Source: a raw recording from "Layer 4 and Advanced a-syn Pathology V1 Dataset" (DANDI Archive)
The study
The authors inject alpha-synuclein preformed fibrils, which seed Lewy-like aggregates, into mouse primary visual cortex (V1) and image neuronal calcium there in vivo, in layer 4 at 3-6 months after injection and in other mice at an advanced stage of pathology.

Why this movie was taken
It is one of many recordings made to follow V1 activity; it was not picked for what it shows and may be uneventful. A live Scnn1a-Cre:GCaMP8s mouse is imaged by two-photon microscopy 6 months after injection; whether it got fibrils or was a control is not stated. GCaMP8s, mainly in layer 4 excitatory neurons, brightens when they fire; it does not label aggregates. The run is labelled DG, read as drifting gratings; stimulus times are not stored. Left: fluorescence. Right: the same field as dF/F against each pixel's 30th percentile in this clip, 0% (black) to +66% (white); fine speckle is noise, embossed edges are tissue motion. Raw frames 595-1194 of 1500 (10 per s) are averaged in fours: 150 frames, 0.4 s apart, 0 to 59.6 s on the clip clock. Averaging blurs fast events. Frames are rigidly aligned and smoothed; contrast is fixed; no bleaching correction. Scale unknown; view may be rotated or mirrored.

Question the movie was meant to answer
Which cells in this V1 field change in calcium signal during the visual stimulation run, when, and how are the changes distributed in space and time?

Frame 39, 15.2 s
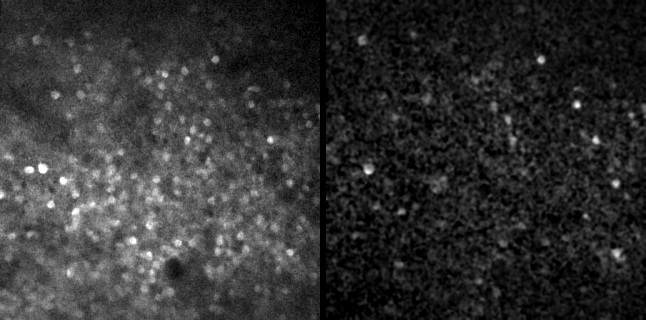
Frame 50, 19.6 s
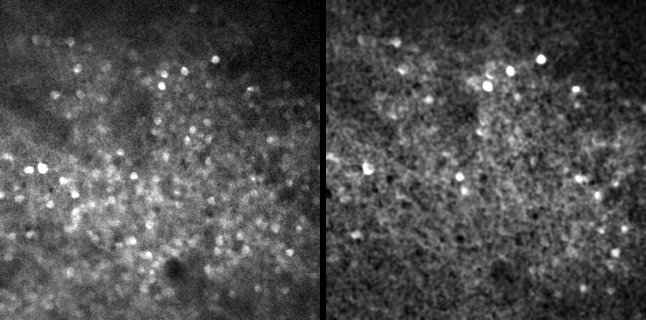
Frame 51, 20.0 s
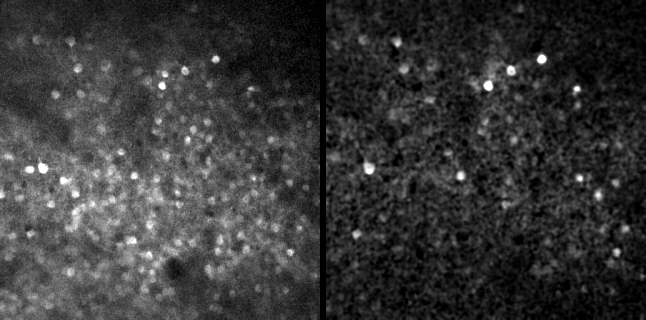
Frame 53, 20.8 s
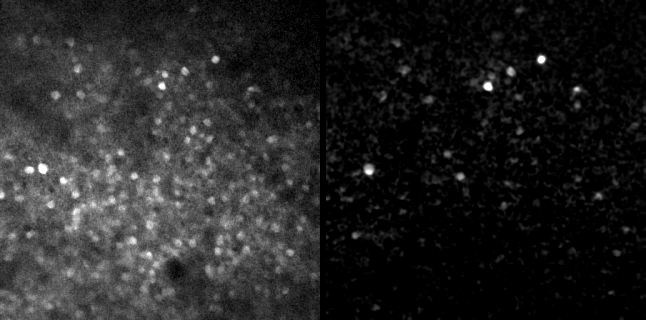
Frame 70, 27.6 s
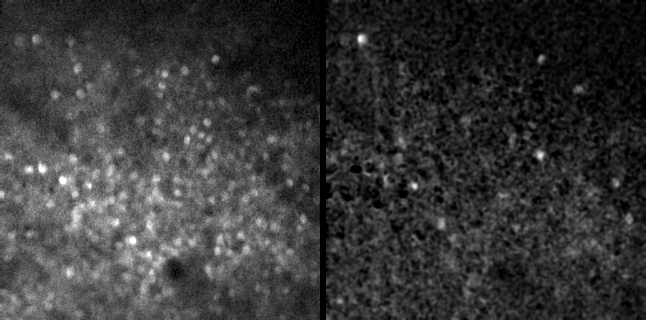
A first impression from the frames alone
Some cells seem to reappear about 24 s later, six shared cycles, hinting at a repeated stimulus sequence. Seen in the frames: matched positions recur at a similar spacing. The two upper-left cells lit together at 24.4-25.2 s are lit together again at 49.2 s, both times in a shared low. The cell above the centre that is strongest at 11.6 s is up at 35.6 s and again at 59.6 s. The upper trio is up at 19.6-20.0 s and weakly at 43.2-44.0 s, and a mid-right cell is up at 20.0-20.8 s and 44.0 s. The right-of-centre cell is on from 25.6 s and again from about 49-51 s. Inference: if 4 s is one trial, 24 s would be six trials in a fixed order, and each recurrence would mark a preferred condition. This would tie cells to stimuli without stored stimulus times. Caution: the matches were picked by eye from sampled frames. Several of these cells also fire at other times; one upper-left cell is also up at about 30 s and the cell above the centre at 31-33 s. Coincidence is therefore a real possibility.

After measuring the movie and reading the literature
The 24-second repeat is probably coincidence
Some visual-cortex cells did light up twice about 24 seconds apart, but in one minute of film these repeats were about as common as a shared 4-second beat and slow shared episodes would give by chance, so they do not show that the visual stimuli came round every 24 seconds.

The decisive tests, the stimulus script and the full 1500-frame run, were not available. What follows rests on one minute, about 2.5 possible cycles of 24 s.

The flashes are real. Neuropil-corrected traces show the named layer 4 somata brightening near the times quoted. Pairs at 24 +/- 0.8 s occur in 6 of 8 named cells, or 4 of 8 with a stricter event threshold; 20 of 40 or 14 of 35 events have a partner. That sounds impressive until the background is known. The field has a 4 s global beat, with 63-65% of event peaks within 0.8 s of its mean phase against 40-50% by chance. Cells also rise together: three named cells share slow episodes at about 24-31 and 47-58 s, and another group moves at r 0.76-0.92. So the matches are a few shared episodes, not six independent ones.

Shuffling 4 s blocks jointly keeps beat and co-activity but destroys order. Against that null, named-cell pairs are 10 against 6.7 expected (p 0.12) or 7 against 5.0 (p 0.24). Across the field, 24 s gives trial-pattern p 0.25, 95 event pairs against 80 or 13 against 14, and no peak over 20 and 28 s. None of five other movies has the lag-specific excess.

Some results favour the reader. Plain autocorrelation gives p 0.02 at 24 s, though 20 and 32 s are higher. The reader's proposed comparison with 8-20 s is significant with an 8 s high-pass but not with a 5 s one, and is also significant in mouse 1302, without a 24 s peak. Shifting each cell independently gives significance too, but that null removes co-activity. Injected cycles were caught only about half the time in strong cases and 5/40 in the weakest. I therefore leave 7% for a true 24 s order.

A 32 s recurrence, eight beats, emerged after looking: main-clip max-corrected p 0.007 or 0.04, combined six clips 0.002 or 0.018. But the trial test gives 0.065, event pairs are 61 against 60, and two mice lack it. I give it 25%.

Four-frame averaging cannot create a 24 s cycle; the short excerpt and sampled stills help coincidences look periodic. Focus may contribute to the global beat. That the beat is the stimulus, and the episodes arousal, is untested. No source paper was found. The nearest work opened showed gratings in a known fixed order; even a confirmed cycle would describe the protocol, not new biology.

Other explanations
(a) Fixed six-condition order, 24 s: positive only in the less specific tests above; combined lag contrast over six clips p 0.93-0.96. About 7%.

(b) Fixed eight-condition order, 32 s, chosen after looking. For: main clip max-corrected p 0.007 (onsets) and 0.04 (dF/F); combined six clips 0.002 and 0.018; main clip contrast p 0.003-0.005 with co-activity kept; present without the named cells; positive in all four overlapping field halves. Against: trial-level test max-corrected p 0.065; event pairs at 32 s 61 v 60 and 11 v 10; named cells 6 v 5.3; none in mice 1302 and 1780 (2 of 5 movies; onset p 0.515 and 0.742); only 3 of 5 others below 0.05 in the onset version, 1 of 5 in dF/F; mouse 1159 p 0.17-0.21 with co-activity kept; no common sequence across clips at equal run time. About 25%. It is compatible with the best explanation of the 24 s matches, so these odds overlap.

(c) Shuffled order with chance recurrence of a condition: part of the best explanation; cannot be separated without the log.

(d) Motion, focus, stray light: image shift has almost no 4 s part (0.07-0.08 of its sd) and modulation scales with brightness (4-5%), but focus correlates -0.49 with neuropil, so part of the global beat could be axial movement or brightness-driven change in the focus measure. Cannot explain local somatic events. About 5% as cause of the matches.

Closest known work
Nearest opened: PMC8397766, mouse V1 two-photon imaging with 12 grating directions shown in order, 2 s on and 4 s grey, eight repeats. Same: a fixed grating order, under which tuned cells should recur every cycle (72 s by its stated timing, my sum). Differs: order known, GCaMP6s, no fibrils mentioned in the passages read. Left as new: nothing established; at most a blind guess at this dataset's stimulus cycle.
PMC9981605 (opened): gratings in random or predictably rotating order in mouse V1; order known, question is expectation.
PMC8643497 (opened): alpha-synuclein fibrils, awake two-photon imaging of somatosensory layer 2/3; no grating or recurrence analysis in the passages read.
PMC7092962 (opened) and PMC4338011 (opened): grating responses by depth, and V1 ensemble patterns awake and anaesthetised; passages read do not test cycle length.
PMC6136155 (not opened, abstract): uses correlation between responses to two known stimulus repeats as a benchmark.

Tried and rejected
Plain autocorrelation (p 0.02 at 24 s) and 24 s minus mean of 8-20 s: sensitive to the high-pass, which pushes 8-16 s down. Independent circular shifts: break co-activity and so overstate significance. Matching similarity matrices across movies at equal run time: r -0.06 to 0.09, no match. Frame duplication and lateral motion: none found. Needed but impossible here: all 1500 raw frames, the stimulus script, and running or pupil records. Power is low: period-32 injections were caught in only 7-16 of 40 runs, so its absence in two mice is weak evidence.

